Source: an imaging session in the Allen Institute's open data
# VIP cells in primary visual cortex answer a missing picture most strongly once that picture has been repeated

When a picture flashes at a steady beat and one flash is left out, the VIP interneurons of mouse visual cortex become active. That much is well known. In the mouse described here, the size of the response depended on the last few seconds of seeing. If the picture had only just replaced another, VIP cells in primary visual cortex (V1) responded weakly to the gap. After five or more showings of the same picture they responded almost three times as strongly. This held even when the mouse ignored the change of picture and ran straight through it.

The same cells became more active still when the flashes stopped for good, and they stayed active for minutes. Together these observations suggest V1 cells that are held down by pictures, most firmly by a picture that has just arrived. VIP cells in the anteromedial visual area (AM) behaved differently. Most made little of a missing flash, and one of them came on nearly every time the mouse stopped running.

## The circuit and the experiment

VIP cells are inhibitory neurons named for the vasoactive intestinal peptide they make. Other work has shown that they inhibit somatostatin interneurons, which in turn inhibit excitatory cells, so VIP activity tends to free the local circuit from inhibition. Somatostatin cells also inhibit VIP cells. The two types have opposite tastes in V1, where VIP cells favour faint stimuli and are suppressed by strong contrast (Millman and colleagues, eLife, 2020). Running generally excites V1 VIP cells (Pakan and colleagues, eLife, 2016).

This Allen Institute session followed VIP cells in a five-month-old female mouse, using the calcium indicator GCaMP6f at about 11 frames a second. Twelve cell bodies lay 185 µm deep in V1 and nine lay 167 µm deep in AM, both in layer 2/3. Six further V1 signals appeared to come from branches of VIP cells and are not counted as cells. Activity is given as a percentage of each cell's resting fluorescence, a rough scale that probably understates changes in dim cells.

For an hour, one of eight natural pictures flashed for a quarter of a second, followed by half a second of grey. The mouse earned water by licking when the picture changed. There were 285 changes and 183 omitted flashes. Five minutes of grey came before and after the task, and then a 30-second film played ten times. The mouse had trained on other pictures and had met this set in three earlier sessions. She ran for 92% of the task, typically at 31 cm/s.

All measurements below come from this one session. Excitatory and somatostatin cells were not recorded, so every mechanism offered is an inference.

## V1 cells climb in the grey, and AM cells do so much less

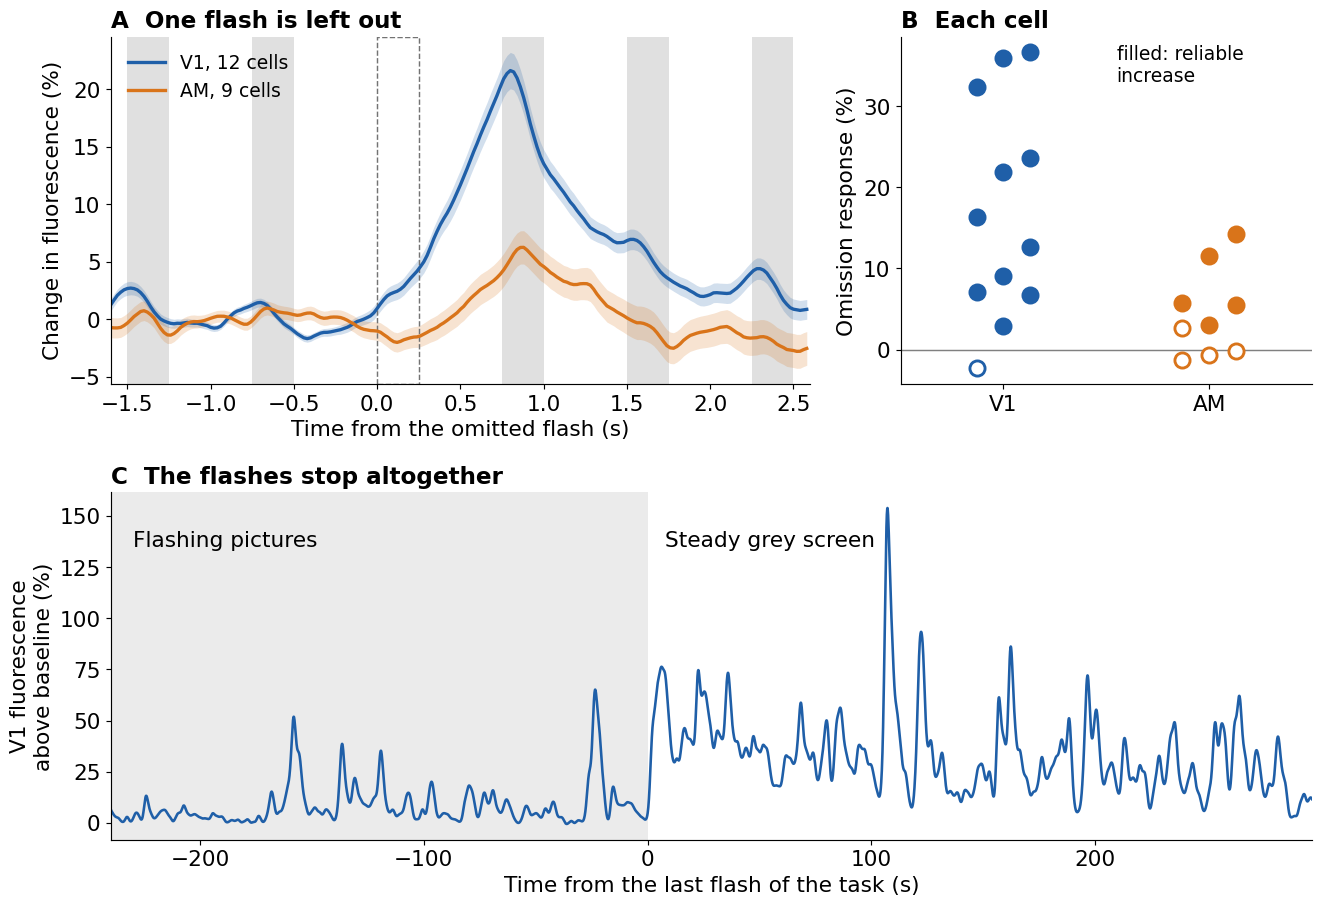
V1 cells rose during each grey interval and turned downward about 50 ms after the next picture appeared. When a flash was omitted, the climb continued and steepened until the following flash cut it off (panel A; shaded bars are flashes). It reached about six times the height of the ordinary ripple between flashes.

Eleven of the 12 V1 cells responded reliably. The omission response, meaning the rise from the time the flash was due to around the time of the next one, averaged 17% across the 12. Running speed did not change during the gap. Removing all the background glow around each cell still left a response of 15%.

In AM, five of nine cells responded reliably, and the average was only 4.5% (panel B). One typical V1 cell could tell an omission from an ordinary flash on 67% of held-out trials, where chance is 50%. Three V1 cells reached 78% and all twelve reached 83%. The nine AM cells together managed 65%, no better than one V1 cell. With one small patch of each area, this difference may be local.

The pattern may reflect the stage of learning. Garrett and colleagues (eLife, 2020) found that novel pictures drive VIP cells, whereas familiar pictures suppress them and bring out the climb during omissions. In their fourth session, the only one examined here, these once-novel pictures produced the familiar pattern in V1. Just one V1 cell showed the opposite rhythm, peaking weakly about 0.4 s after each picture appeared and dipping by 2% when it was omitted.

## A change of picture resets the omission response

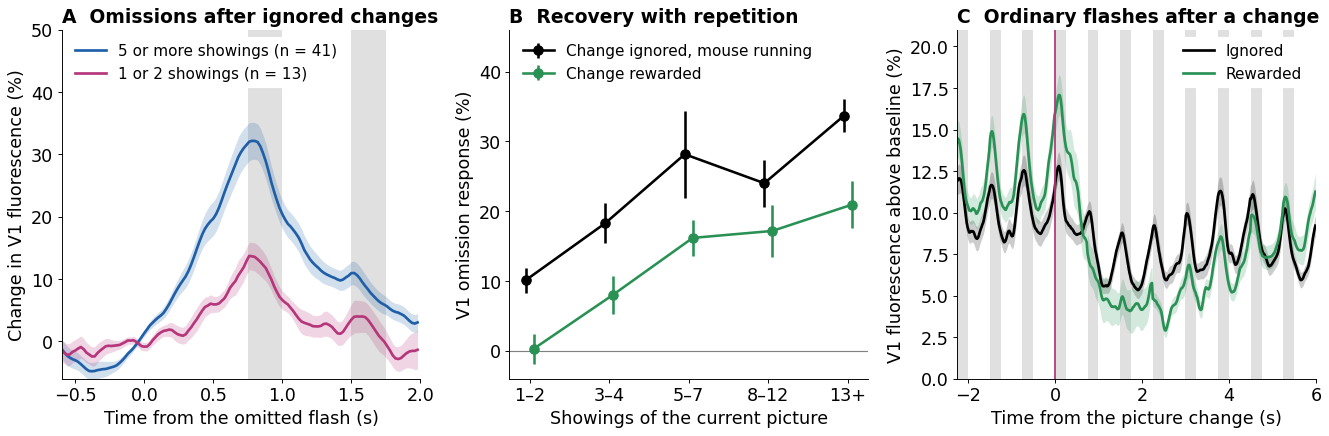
The clearest evidence comes from changes that the mouse ignored, mostly in the second half hour, when she neither licked nor drank and was still running. After one or two showings of the new picture, an omission raised V1 cells by 10% (13 omissions). After five or more showings it raised them by 28% (41 omissions; p = 0.0001; panel A). All 12 cells differed in this direction. So did the nearby branches, whose responses grew from 25% to 60%. In AM the difference was not reliable.

Behaviour was closely matched between the two groups. Running speed was 32 against 33 cm/s, and pupil diameter differed by about 1%. The growth with repetition appeared separately among the earlier and the later of these omissions. It remained after allowing for which picture was showing and how recently another flash had been omitted. Most of the recovery took five to seven showings, or four to five seconds (panel B).

After rewarded changes the reset was complete. The response was 0.3% after one or two showings and 19% after five or more. The mouse also stopped to drink at those moments, so this comparison mixes vision with behaviour.

The reset could be seen without any omission (panel C). After an ignored change, V1 activity fell from 10% above rest to 6.7%, and it recovered over about four seconds. It fell almost as far, to 7.6%, when the mouse did not slow at all. After a rewarded change it fell from 12% to 5%, and 16 of the 21 cells in the two areas were reliably suppressed. Reward is known to excite most VIP cells during initial learning of an auditory task (Szadai and colleagues, eLife, 2022). In this practised mouse, suppression dominated the seconds after reward, although stopping without any reward lowered V1 cells just as much.

One likely mechanism is adaptation elsewhere in the circuit. A newly arrived picture would drive fresh excitatory cells, which would recruit somatostatin cells and leave VIP cells strongly inhibited. As that drive fades with repetition, VIP cells would escape more easily in each gap. The alternative is that the circuit builds an expectation of the particular picture and signals its absence. Both accounts predict growth with repetition.

## V1 cells stay active for minutes when the flashes stop

The end of the task helps to weigh those accounts, because it is an omission that never ends. V1 cells climbed well beyond their usual omission response, averaging 68% above rest between three and ten seconds after the last flash (first figure, panel C). In repeated bursts, they averaged 33% across the five minutes of grey, against 9% in the last five minutes of the task. Eleven of the 12 cells increased, nine of them clearly, and the group was still at 23% in the fifth minute. The AM average rose later and less, from 14% to 27%. Only three of the nine AM cells took part, and one supplied most of that rise.

The mouse had just earned a reward and sped up as the flashes ended, which may have enlarged the first peak. Running does not explain the lasting rise, however. Counting only moments of fast running, V1 activity was four times higher on grey than during the flashes. The pupil was 6% wider on grey, but the difference in activity remained at matched pupil size.

A signal that meant only "the flash due now is missing" should not last for minutes. Release from suppression would, and it fits electrical recordings in which visual cortical firing ramps through an omission with no break at the expected time (Nitzan and Buzsáki, Science Advances, 2025). Simple release may not be the whole story. On the identical grey screen before the task, V1 cells averaged only 16%. An hour of flashes may leave a slow rebound, or the mouse may have been in a different state by then. The transition happened only once.

## The omission response survives loss of interest

The mouse caught 75% of changes in the first 35 minutes and only 4% after the fortieth minute. She kept running and her pupil was wider, so she was probably sated and still alert.

V1 cells went on responding to omissions. With the mouse running and the picture well repeated, their response was 21% while she worked and 28% after she gave up (p = 0.03). That modest increase cannot be separated from the passage of time.

The response was weaker when she paused, at 10% below 15 cm/s against 23% at higher speeds. She was licking around nearly all of the 14 slow omissions, however, so slowing and licking cannot be told apart. When she was not licking she almost always ran, and the response then bore no relation to her speed.

The cells said little about success. Over the whole hour, V1 activity looked higher before caught changes than before missed ones. The difference was not reliable within the period when the mouse was working, and there all 21 cells together predicted the outcome at best weakly.

The omission response therefore does not require the pursuit of reward. A guess, in line with other work on running, is that locomotion supplies a background excitation to V1 VIP cells, and that the visual input determines how much of it is expressed.

## Each picture slowly sets its own level of activity

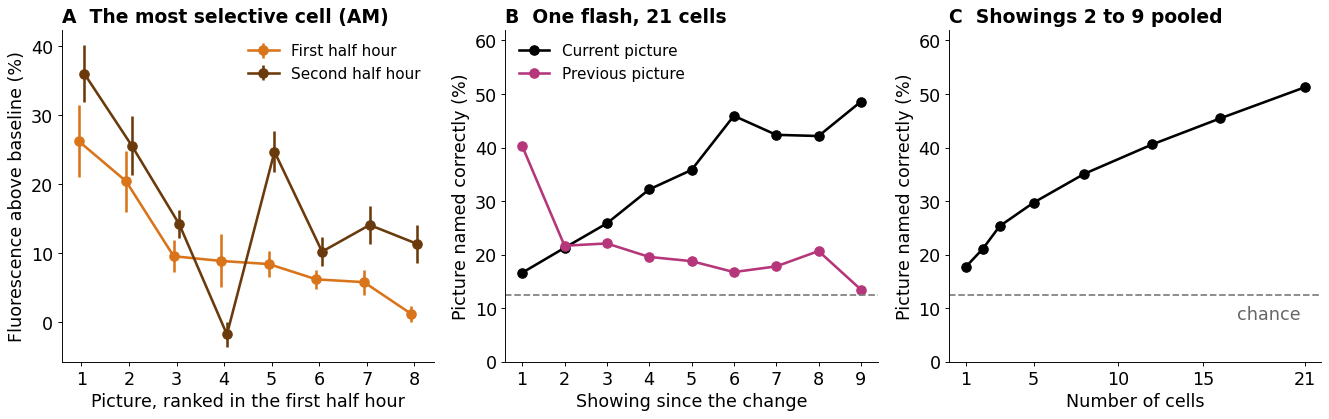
Although pictures mostly suppressed V1 cells, different pictures left the cells of both areas at different levels. In 20 of the 21 cells, activity during a run of repeats depended on which picture was showing, after allowing for running, pupil size, eye position, reward and time. The effect was usually modest, accounting for a median 13% of the remaining variation between runs. The most selective cell, in AM, sat at 31% above rest for its best picture and 3% for its worst (panel A).

Most of this information arrived slowly (panel B). On the first showing, the 21 cells identified the new picture on only 17% of held-out trials, where chance is 12.5%. They identified the previous picture on 40%. By the sixth showing they identified the current picture on 46%. Lingering calcium explains part of the delay, since allowing for each cell's level before the change raised first-showing accuracy to 26%. The later improvement remained. The mouse licked about 0.43 s after a change, and by then the shift in activity identified the picture on 22% of trials. A little information thus came early, but the full pattern formed too late to guide her decision.

The information was spread across cells. With the second to ninth showings pooled, one cell gave 18% accuracy, five gave 30%, twelve gave 41% and all 21 gave 51%, with no plateau (panel C). Behaviour alone gave 16%. The signal lay mainly in sustained levels, because brief calcium transients on single flashes identified the picture only 12–19% of the time. Background glow carried nearly as much picture information as the cells, but removing it entirely left their accuracy unchanged.

Preferences were only partly stable. A cell's profile across the eight pictures correlated at a median of about 0.4 between the first and second half hour, against 0.7 between random halves of the trials. The drift was gradual, with no clear step when the mouse gave up the task, and slow movement of the tissue may have contributed.

Each VIP cell probably receives its own mixture of picture-selective excitation and inhibition. As the general suppression after a change wears off, those differences would become visible.

## One AM cell signals stopping

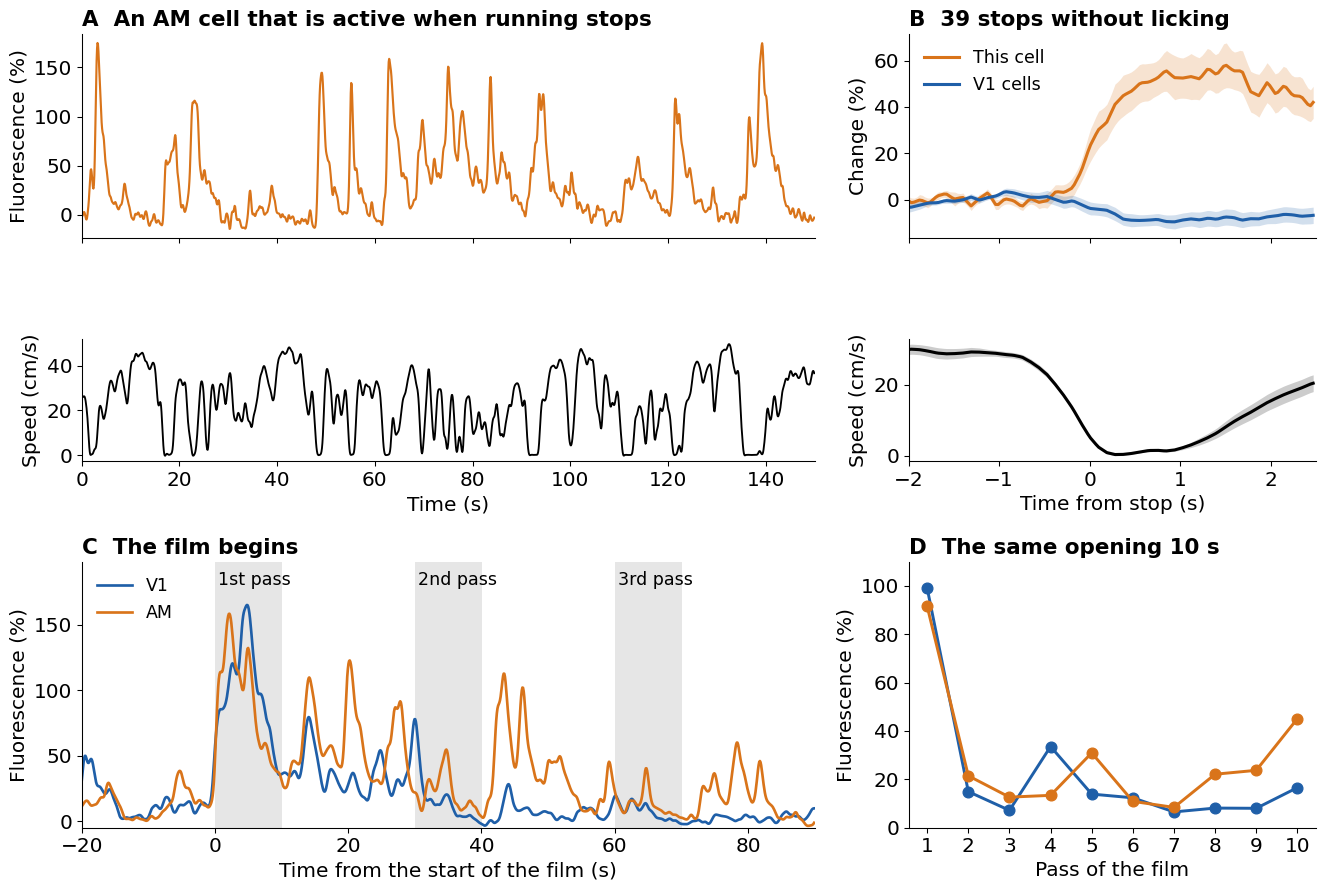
The most unusual cell reversed the usual relation between VIP cells and running (panel A). During the task it sat at 71% above rest when the mouse was still and 12% when she ran fast. Its correlation with speed was −0.58, and the relation held during both grey periods and the film.

The cell needed neither reward nor licking. There were 39 stops with no lick or picture change nearby, most of them outside the task. It rose on 36, by 51% on average, while V1 cells fell by 9% (panel B). Its rise followed the slowing by about 0.3 s, some of which is the indicator's own lag, so it more likely reports a stop than causes one. Allowing for sideways brain motion, licking and pupil size left a correlation of −0.47. This one cell distinguished stillness from running with 82% accuracy, better than all twelve V1 cells together at 77%.

Five other AM cells leaned weakly the same way during the task, with correlations between −0.12 and −0.22, small enough that movement of the tissue in depth could contribute. In all, six of nine AM cells were reliably less active at higher speed, against one of twelve in V1. V1 cells dipped at stops but otherwise tracked speed poorly, with a median correlation near zero in this almost constantly running mouse. Pupil size, a sign of arousal, related alike to both areas: 18 of the 21 cells were slightly more active when the pupil widened.

In this mouse, then, running did not excite all VIP cells in visual cortex. As a guess, the stop cell belongs to a distinct VIP subtype, or is inhibited by neighbours that running excites.

## The start of the film recruits both areas, once

The strongest ten seconds of activity in the whole session came when the film began (last figure, panels C and D). The 21 cells averaged 96% above rest. When the same opening returned 30 seconds later they averaged 18%, and every cell was lower. Eighteen of the 21 were more active on the first pass than on any of the other nine. V1 and AM, so different during omissions, responded almost equally.

The mouse had been moving haltingly. She stopped briefly as the film appeared and then broke into a fast run, so a startle may have contributed. Running and pupil size alone do not account for the burst. Seventeen other sharp accelerations produced at most 30%, a later pass at the same average speed produced only 7%, and passes with a wider pupil produced at most 29%. Only the first pass followed minutes of grey, so the trigger may have been that transition and not the film's content. Not every onset after grey had this effect, though, for the first flashes of the task produced no burst in V1.

This single event limits the idea that visual input simply holds VIP cells down. It also runs opposite to the reset: a switch between known pictures lowered VIP activity, whereas an abrupt switch from grey to a moving scene raised it. The cells may combine two influences. One would be a local suppression that is renewed by each new picture and eases with repetition. The other would be a widespread excitation, perhaps neuromodulatory, that is reserved for larger surprises. If so, the release of excitatory cells by V1 VIP cells during this task should be weakest just after a change and strongest when the input has been monotonous or absent.

